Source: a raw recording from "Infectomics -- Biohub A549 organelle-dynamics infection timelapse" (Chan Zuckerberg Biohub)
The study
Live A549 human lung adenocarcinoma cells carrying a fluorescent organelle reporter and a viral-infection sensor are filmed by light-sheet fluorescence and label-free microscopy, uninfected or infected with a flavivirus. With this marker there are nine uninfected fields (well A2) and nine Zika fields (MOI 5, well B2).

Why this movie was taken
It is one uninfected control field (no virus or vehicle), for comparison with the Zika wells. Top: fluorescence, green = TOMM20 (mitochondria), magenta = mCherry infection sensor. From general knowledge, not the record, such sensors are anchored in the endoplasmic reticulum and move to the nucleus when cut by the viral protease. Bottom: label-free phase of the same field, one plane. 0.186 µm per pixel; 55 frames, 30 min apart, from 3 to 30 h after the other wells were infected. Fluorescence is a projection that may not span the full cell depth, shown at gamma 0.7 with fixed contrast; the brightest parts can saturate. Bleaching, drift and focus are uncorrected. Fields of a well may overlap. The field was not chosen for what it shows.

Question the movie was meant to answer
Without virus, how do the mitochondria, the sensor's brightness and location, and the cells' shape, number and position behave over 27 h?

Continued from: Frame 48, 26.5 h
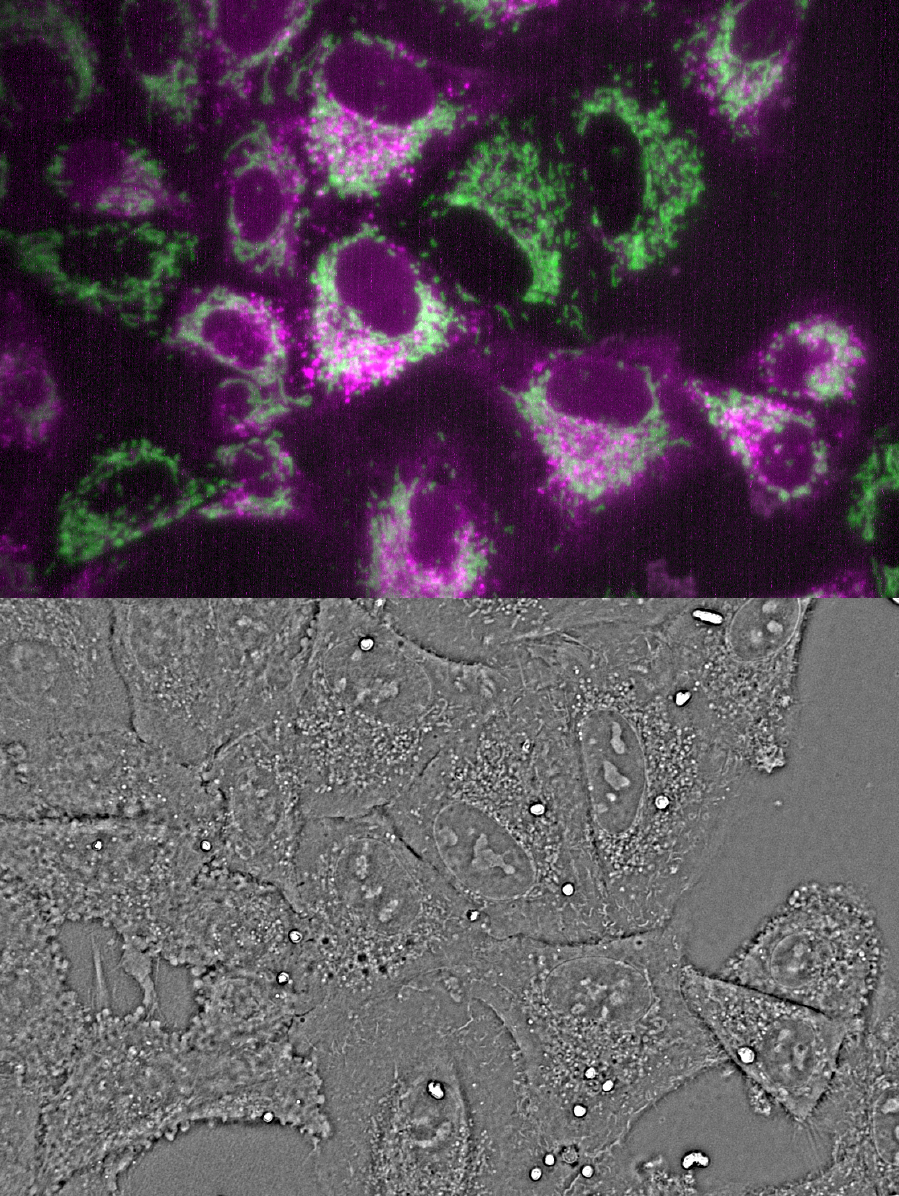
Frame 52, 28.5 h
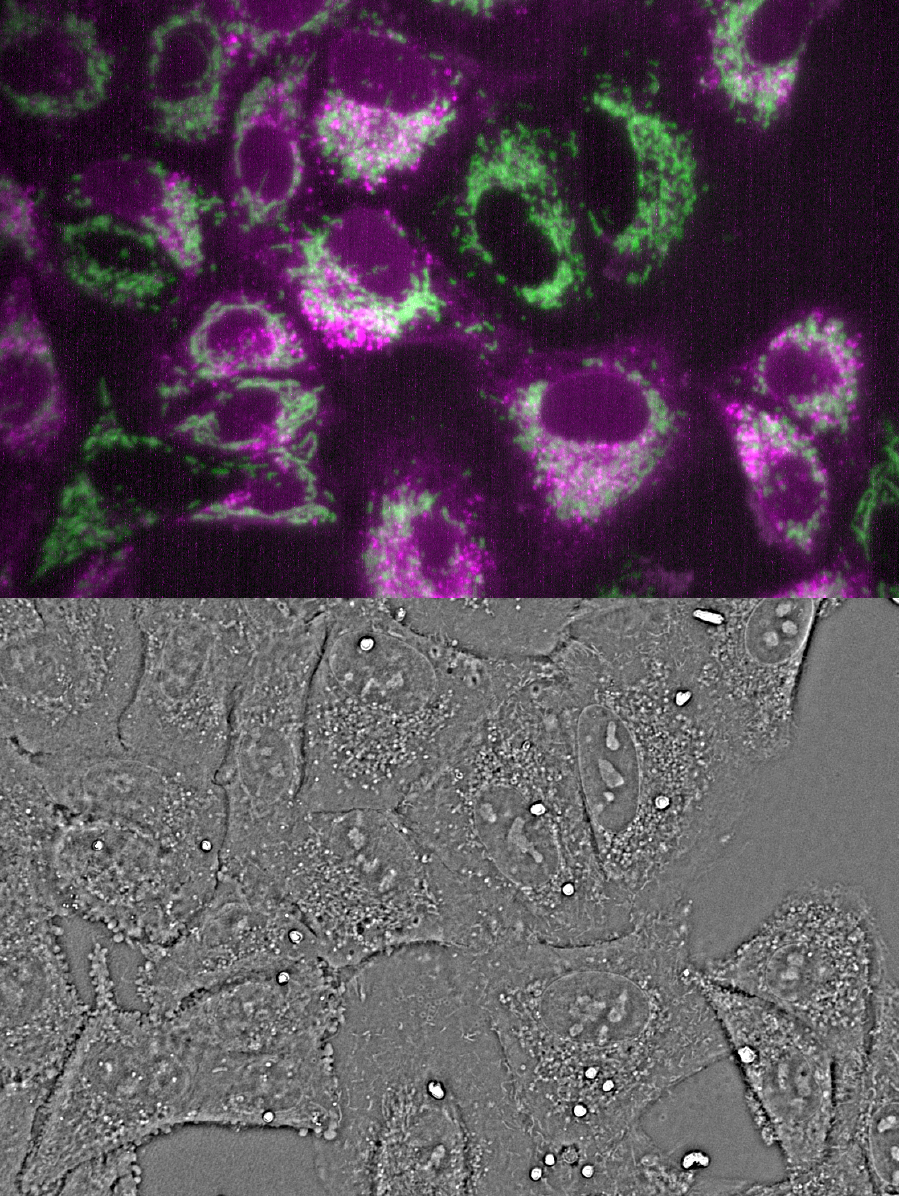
The newest daughters re-enter interphase. By 27.5 h their small nuclei have enlarged and their short mitochondrial networks have become long tubules framing them, probably through restored fusion and microtubule transport. One sister lines its free edge with mitochondrial strands. As these cells re-spread, the fibre-crossed gap beside them narrows to a slit by 28.0 h, probably by protrusion from its margins, then begins to reopen at 28.5 h.

The low-sensor cell at the left draws in from its stretched shape. Its mitochondria look short and blurred at 27.5–28.0 h, then ring a dark nucleus at 28.5 h inside a rounded, blebby phase outline; this could be contraction or early mitosis, and division is not seen. The squeezing cell shifts mitochondria and sensor from nearly surrounding its nucleus to a cup on its leading side. In the wide-nucleus cell's left daughter, mitochondria instead extend around the nucleus, while its sister keeps an outer crescent.

Nuclear haze remains steady in sensor-bearing cells and low-sensor nuclei stay dark, so the baseline pool persists without virus; no death is visible.

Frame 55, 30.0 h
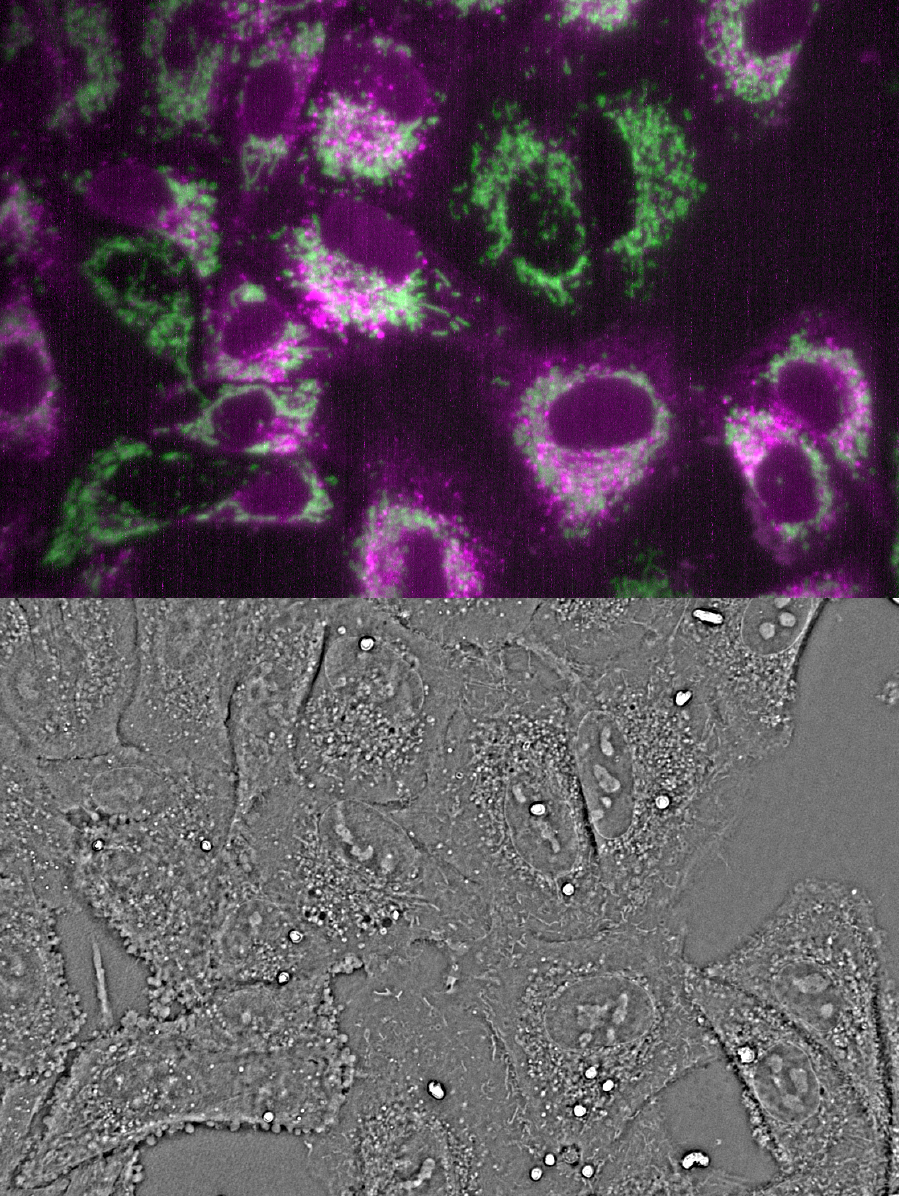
The low-sensor cell at the left elongates again instead of dividing. Its rounded body becomes a diagonal wedge by 29.0 h, and by 30.0 h a thin mitochondrial strand trails toward the newest daughters. This makes the early mitosis considered at 28.5 h unlikely and favours a transient contraction. The gap beside it widens again, so neighbours here do not hold a stable seal.

The newest sisters continue polarizing. Mitochondria and sensor puncta that lay around or over their nuclei gather to one side, leaving clearer, hazed nuclei. In the squeezing cell, a dense mitochondrial patch loosens into separate tubules pointing ahead, probably along microtubules, while the taut margin in front breaks up, perhaps as thin lamellae spread and overlap. The wide-nucleus cell's left daughter shifts its nucleus against its sister, and short mitochondria now overlie it.

Nuclear haze is level or slightly lower in most tracked sensor-bearing cells; it looks clearer where organelles move aside. Low-sensor nuclei stay dark and puncta persist. Over 27 h, this control field therefore shows at least nine divisions and probably a tenth, no visible death, mostly tubular interphase mitochondria and no convincing protease-like relocation.

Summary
Uninfected A549 cells crawl, contact neighbours and divide, and their organelles are rearranged with each change of shape. At 3.0 h they are subconfluent, with mostly tubular mitochondria packed around their nuclei. At least nine divisions follow: two by 6.0 h, then by about 10.0, 15.5, 19.0, 20.0, 24.0, 25.5 and 26.5 h, with a probable tenth at the upper left near 26.0 h. The two paired cells of the first frame divide separately (24.0 and 26.5 h), so they were not one binucleate cell. Dividing cells typically round up on retraction fibres with short, dispersed mitochondria, probably through mitotic Drp1 activity (PMC8595210). Daughters re-spread within about an hour, regain tubules and often gather mitochondria and sensor on one side of the nucleus, probably around the centrosome.

Between divisions, cells polarize, contract and re-spread. The isolated cell keeps switching its ruffled front until about 9.5 h, and processes link it to a neighbour by 12.0 h. Another cell squeezes between neighbours at 11–15.5 h and continues past them. By 30.0 h the field is more crowded but still has gaps, and some margins bleb. No death is visible.

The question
Partly answered. Mitochondria stay mostly tubular and perinuclear, with brief mitotic fragmentation; some look short at 30.0 h, and TOMM20 dimming, focus or bleaching may contribute. Sensor puncta persist beside nuclei throughout. Nuclear haze above background shows no common trend: it falls then levels in the lower paired cell, dips and recovers in the upper central daughter (7.5–30.0 h), and rises almost twofold in the squeezing cell after about 22 h as its perinuclear sensor also rises. It usually stays near a fifth to two-fifths of the cell's own bright perinuclear signal, while low-sensor nuclei stay near background. No nucleus outshines its perinuclear sensor. In one Zika field of this plate, by contrast, the brightest organelle-poor sensor signal, mostly nuclei, rises almost fivefold from 3 to 30 h, against about 1.5-fold here. Cells alternate between spread, contracted and rounded shapes. Their number rises through division and probably entry from outside, while migration and stage drift both shift positions. One field cannot represent the well.

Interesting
1. Sensor level seems inherited. The low-sensor wide-nucleus cell gives two low-sensor daughters (15.5–30.0 h). Stable differences in transgene expression could leave some lineages poor reporters of infection. Fairly sure of the pattern, not the cause. Test: sort low and high cells, clone them, and challenge with virus.

2. Nuclear haze gives way to a dark core in mitosis and returns in daughters (20.0–21.0 and 25.0–26.5 h). Some mCherry may be free of its membrane anchor without virus, through background cleavage or soluble expression; mCherry alone has been seen in nuclei of uninfected HeLa cells (PMC13399571). Moderately sure, since projection adds overlying signal. Test: confocal sections, immunoblotting, and a cleavage-resistant sensor.

3. The squeezing cell carries mitochondria, sensor and dark vesicles ahead of its nucleus; by 18.5 h its pouch splits into two arms, which later merge. Forward organelles might supply energy locally or help explore paths, or might simply follow centrosome position. The ordering is clear, its function a guess. Test: label centrosomes in microchannels and disrupt microtubules or Miro1.

